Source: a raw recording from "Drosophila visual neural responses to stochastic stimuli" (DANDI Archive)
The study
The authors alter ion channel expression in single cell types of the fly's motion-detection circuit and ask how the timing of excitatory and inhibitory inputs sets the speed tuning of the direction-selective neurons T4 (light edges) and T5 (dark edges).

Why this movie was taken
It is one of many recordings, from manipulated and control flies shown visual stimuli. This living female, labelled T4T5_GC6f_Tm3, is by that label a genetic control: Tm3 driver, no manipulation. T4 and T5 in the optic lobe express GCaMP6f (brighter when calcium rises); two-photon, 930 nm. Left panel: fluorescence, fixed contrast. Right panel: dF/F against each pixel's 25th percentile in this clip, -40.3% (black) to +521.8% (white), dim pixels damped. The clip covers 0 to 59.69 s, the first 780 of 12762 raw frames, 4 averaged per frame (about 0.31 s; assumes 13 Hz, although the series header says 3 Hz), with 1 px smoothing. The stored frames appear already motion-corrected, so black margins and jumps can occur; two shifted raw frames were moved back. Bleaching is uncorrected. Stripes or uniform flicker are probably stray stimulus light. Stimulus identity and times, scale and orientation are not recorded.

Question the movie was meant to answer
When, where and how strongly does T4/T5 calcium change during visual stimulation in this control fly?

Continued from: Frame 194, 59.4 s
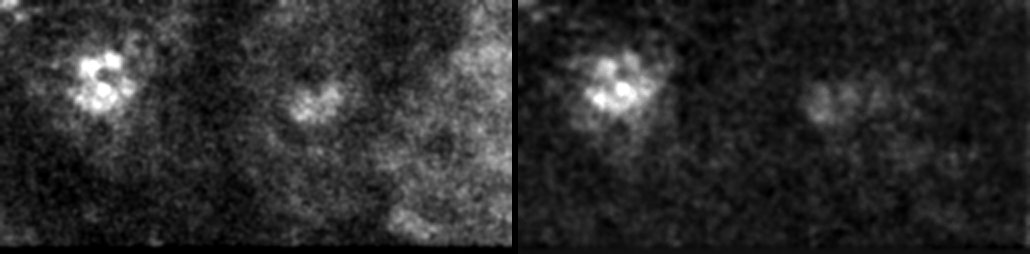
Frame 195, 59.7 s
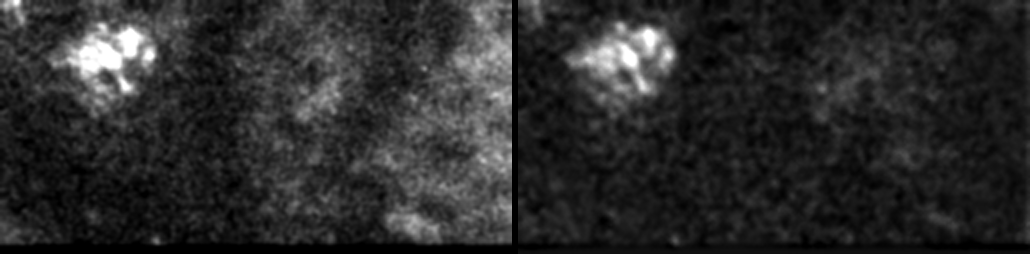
The wave of T4/T5 activity takes a fourth step in the same direction, recruiting more processes in the dimmest band while the middle band falls back. The spot that saturated dF/F at 59.4 s has lost much of its calcium signal, whereas a moderately active spot just ahead becomes the core, now drawn out into a thin strand, probably a neurite with varicosities. New hot spots appear farther along on the gap side, and a weaker strand reaches the opposite side, so more neighbouring columns are probably being driven. The first wave also strengthened near this depth, which suggests a repeatable map of responsive processes.

The middle band's cluster decays to faint haze slightly deeper in, so its stronger recruitment was brief.

The front advances about 13% of the imaged depth, as the first wave did here. Together with the light that has been rising since about 55.5 s, this suggests a repeat of the first stimulus, a light edge moving the same way, and probably T4 activity. The clip ends before this wave exits; the cardinal direction, subtype and speed tuning remain unresolved.

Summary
T4 and T5 turn the timing of excitation and inhibition from columnar inputs into direction-selective calcium signals, laid out as a map of visual space. Here their processes rest near baseline for most of the minute, with brief local waves of GCaMP6f signal.

The first wave (about 8.6–12.9 s) begins at one border of the imaged area in the dimmest and middle bands, then travels to the opposite border. The second (22.5–24.6 s) repeats this route. The third (33.8–36.9 s) and fourth (45.8–48.6 s) run the other way. The fifth (from 57.5 s) follows the original route and is under way when the clip ends. All five cross at about half the imaged depth per second, so edge speed probably changed little.

Most sites switch on and off within about 0.3–0.9 s. Stray light rises around waves one, three and five and falls around waves two and four. Light edges (T4) and dark edges (T5) therefore probably alternate, two in each direction before reversing.

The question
The movie largely answers when and where. T4/T5 calcium rises in five episodes, about 12 s apart, strongest in compact moving groups within the dimmest band: 11.4 s shows the ring of active processes, and dF/F reaches the top of its range at 10.5–12.3, 33.8–35.4, 46.5, 47.4 and 59.1–59.7 s. The middle band is usually weaker, though its base saturates at 10.5 s, and the brightest band barely responds. Frames at 0.0 and 27.1 s show rest.

Within the dimmest band, the probable dark edges evoke roughly half to two thirds of the peak dF/F of the probable light edges. Clipping hides the largest peaks, and the stimulus is inferred from stray light. Cardinal direction and speed tuning stay open, and without a manipulated fly the movie cannot show an effect of channel expression.

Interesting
First, opposite directions recruit neighbouring strips of the dimmest band. The first two waves and the fifth run along the strip away from the gap; the third and fourth run beside the gap (47.4 s), overlapping near the starting border. Both edge types drive each strip. Adjacent lobula plate layers, where T4 and T5 of one preferred direction share a layer and neighbouring layers can prefer opposite motion [PMC5582866], would explain this. I am confident of the separation, less of the layer identity. Subtype-specific drivers with known bar directions would test it.

Second, the most strongly labelled band responds least. Its receptive fields may miss the stimulus, its cells may prefer other directions, or high resting fluorescence may lower dF/F. The contrast is clear, its cause uncertain. Gratings in several directions, with a calcium-independent reference label, would separate these.

Third, some processes stay active in place only after the two probable dark edges: at 24.9–26.8 s, and at 49–54.5 s for a spot beside the gap (seen at 51.1 s). The bright plateaus after waves one and three are silent. A lasting T5 response to darkening is possible, but two cases are few and focus could contribute; confidence is low. Logged stimuli with static dark and bright trials, imaged in volumes, would decide.

